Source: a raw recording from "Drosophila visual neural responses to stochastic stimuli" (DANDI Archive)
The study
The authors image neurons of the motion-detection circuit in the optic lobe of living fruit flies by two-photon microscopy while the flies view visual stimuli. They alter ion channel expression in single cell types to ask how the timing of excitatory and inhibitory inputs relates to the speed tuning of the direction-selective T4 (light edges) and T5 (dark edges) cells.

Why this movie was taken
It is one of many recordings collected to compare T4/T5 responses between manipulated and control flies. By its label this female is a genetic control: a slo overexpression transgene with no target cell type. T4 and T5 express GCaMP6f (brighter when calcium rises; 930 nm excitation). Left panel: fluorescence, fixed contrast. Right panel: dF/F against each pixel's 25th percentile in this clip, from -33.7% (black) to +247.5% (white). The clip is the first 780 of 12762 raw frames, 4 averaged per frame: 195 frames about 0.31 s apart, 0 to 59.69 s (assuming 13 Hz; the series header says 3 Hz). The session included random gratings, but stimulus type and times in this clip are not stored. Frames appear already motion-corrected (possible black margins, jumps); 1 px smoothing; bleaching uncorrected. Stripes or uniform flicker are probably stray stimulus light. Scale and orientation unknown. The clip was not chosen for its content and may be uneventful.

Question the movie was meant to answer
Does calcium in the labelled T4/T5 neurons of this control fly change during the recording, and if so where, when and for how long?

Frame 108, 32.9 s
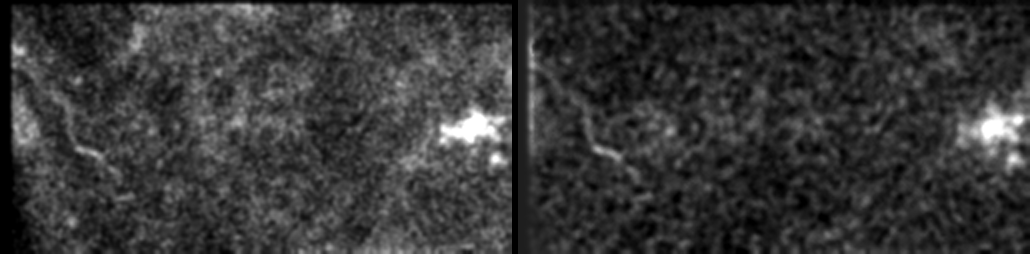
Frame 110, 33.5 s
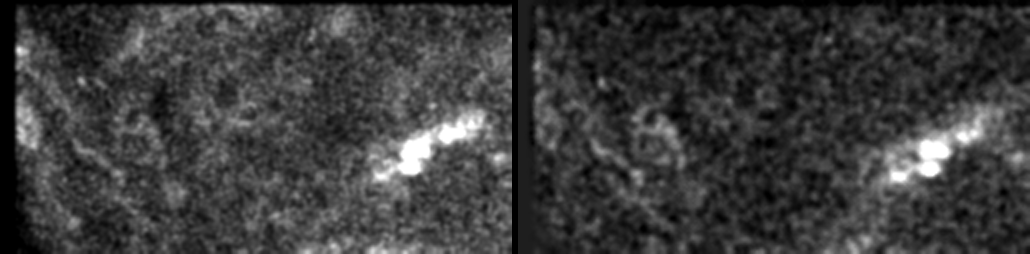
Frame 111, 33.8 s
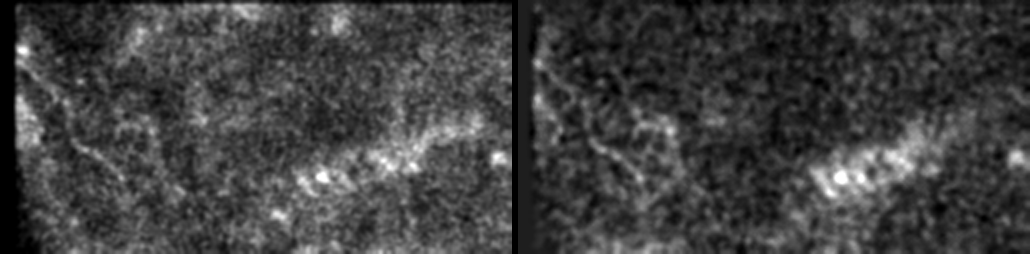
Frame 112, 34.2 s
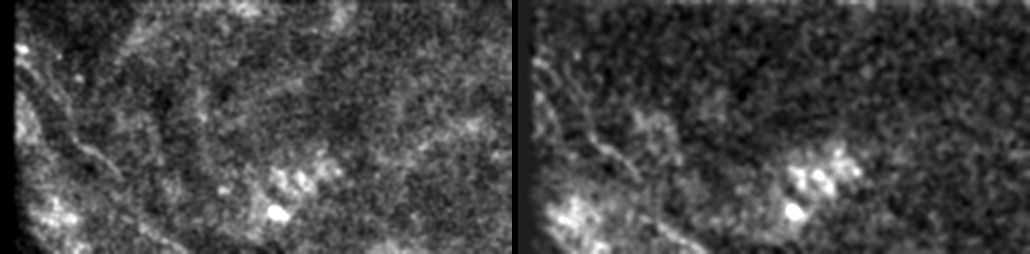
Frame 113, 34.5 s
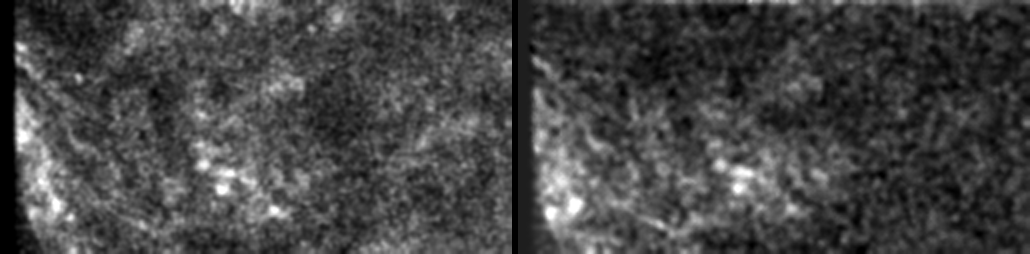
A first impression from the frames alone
A long-lasting satellite spot in the inward sweep lies where the outward sweeps peak. Seen in frames: a compact spot is faintly raised at 32.3 s, before the far-band burst, is bright at 32.9, 33.5 and 33.8 s, and is only a trace at 34.2 s. It therefore lasts more than 1 s, while the adjacent band clears in 0.3-0.6 s. Its place in the close-up nearly matches the peaks of the outward sequences at 13.2 and 25.5 s, whereas the inward burst is centred on the band beside it. A faint spot also appears there near 51.1 and 52.6 s. Inference: two neighbouring processes may have opposite direction preferences, perhaps in adjacent lobula plate layers, with the satellite preferring outward motion and answering inward motion weakly, early and slowly. The notes recorded the spot as out of sequence but did not link it to the outward peak site.

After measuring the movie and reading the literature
One bright spot answers sweeps both ways
In one fly's motion-vision centre, a tiny bright spot beside a direction-tuned band lit up strongly for about two seconds in one of two activity sweeps running each way, so a preference for one direction is not shown; blurring together of two nerve fibres is a plausible but untested cause.

T4 and T5 neurons answer moving light and dark edges, and adjacent lobula plate layers prefer opposite directions. Is a small spot beside a responding band a slow, oppositely tuned neighbour?

First, what failed or could not be done. The display clips the spot in frame 83, so its outward peak is a lower bound. Stimulus times, unclipped data and repeats are missing. A test for two overlapping sources found no difference (p 0.49), and the apparent double humps are only 2.1-2.4 sigma.

The spot is real: one place, faintly visible at rest, registration shifts at most 1 px. During the inward sweep it is raised for eight frames, about 2.5 s, beginning three frames before the band. Such an early run appeared once in 7,500 quiet windows.

The link to outward peaks holds for one of two. At 25 s the peak is this spot, within 0.3 px. At 13.2 s it is a site about 5 px away, and most of the spot's apparent rise is spill.

The proposed tuning is not supported. Two-frame peaks over two outward then two inward sweeps are 182, at least 518, 489 and 100 units. So this spot responds strongly in one of two sweeps each way. Its index is +0.09 raw and -0.13 after subtracting surroundings, while the band is -0.74 and the nearby site +0.58; clipping may hide a moderate outward preference. The inward answer is neither weak nor mainly early: the extrapolated wave arrives at frames 84.0 and 108.3, and the spot peaks at 83 and 108. Slow responses occur both ways. Only the shoulder in frames 105-107 is early.

Three other controls show two outward and two inward sweeps at similar frames; a fourth with large motion agrees weakly, and in the CT1 knockdown the fourth sweep reverses. A shared edge stimulus is my inference. Spots answering sweeps 2 and 3 only occur in 3 of 5 other movies, two of these a poorly steady or manipulated fly. Their rarity does not tell overlap from an unusual cell.

Two differently tuned processes blurred together remain my first choice, at 45%, because oppositely responding sites lie within a few pixels. A single weakly directional process is next, at 27%, and is favoured by the shared centre. Averaging four frames and imaging one plane could have merged separate signals.

Opposite tuning in adjacent layers is known; the source paper could not be opened. What remains is one real spot that answers both ways, with its cause untested.

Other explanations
1. Reader: one outward-preferring process, answering inward weakly, early and slowly: 12%. Against: inward peak 489 is far above its null (67), in sequence, and the outward response is also long; sweep 1 gives little. For: the outward peak is clipped, so a moderate outward preference cannot be excluded.
2. One weakly directional T4/T5 process, or another labelled process: 27%. For: one centre, patterns not distinguishable (p 0.49). Against: weak in sweeps 1 and 4; published direction index about 0.8.
3. Spontaneous activity coinciding with sweeps: 8%. For: shoulder and late rise. Against: both peaks within about 1 frame of the extrapolated sweep.
4. Artefact: 3% for the spot's existence. Against: fixed centre, 1 px shifts, survives ring subtraction. But spill explains most of its 13.2 s signal, and clipping affects amplitudes.
5. Unlisted: 5%.
Opposite-tuned neighbours as such (band and 83,246 site) are supported in this one fly, but are expected from known layering.

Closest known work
Nearest: PMC8769539 (opened): GCaMP6f in T4/T5 terminals, ON/OFF edges, per-pixel direction and contrast indices; states opposite tuning of adjacent layers. Same indicator and neighbouring opposite preferences. What is left as new: only one spot with strong responses both ways, unexplained.
PMC5582866 (opened): direction tuning by pixel, four layers, index about 0.8. No mixed spots in passages read.
PMC13211874 (opened): recordings begin with ON/OFF edges in four directions; another laboratory, so only suggestive of the stimulus here.
PMC5047565 (opened): regions responding to several directions (cardinal and diagonal); opposite directions not seen in passages read.
PMC8371135 (opened): T5 contrast opponency; background.

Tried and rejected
First registration call failed on a library argument; replaced. ROI traces alone made the spot look active at 13.2 s; unmixing removed most. Duration ranking cut the spot's event to 4 frames at 40% of peak and found other spots lasting up to 9; among all strong events in main 12% last 7 or more frames above 2.5 sigma, so the duration is uncommon, not unique. Counts against independence are biased: thresholds force negative association, and even the clear pair 3+4 falls below expectation (18 against 28.5), so 2 against 15.1 is not used as evidence. The multi-hump argument and the claim of equal strength were withdrawn after a check. A 0.76 px shift in x between frames 82-84 and 86-88 did not hold as a pattern difference (p 0.37). Not possible: unclipped raw data, repeats in the full recording, stimulus times.
Processing: four-frame averaging can blur or merge onsets and hide fast components; one plane merges overlapping processes; the 60 s excerpt gives one strong event each way; the dF/F panel was not used for amplitudes.

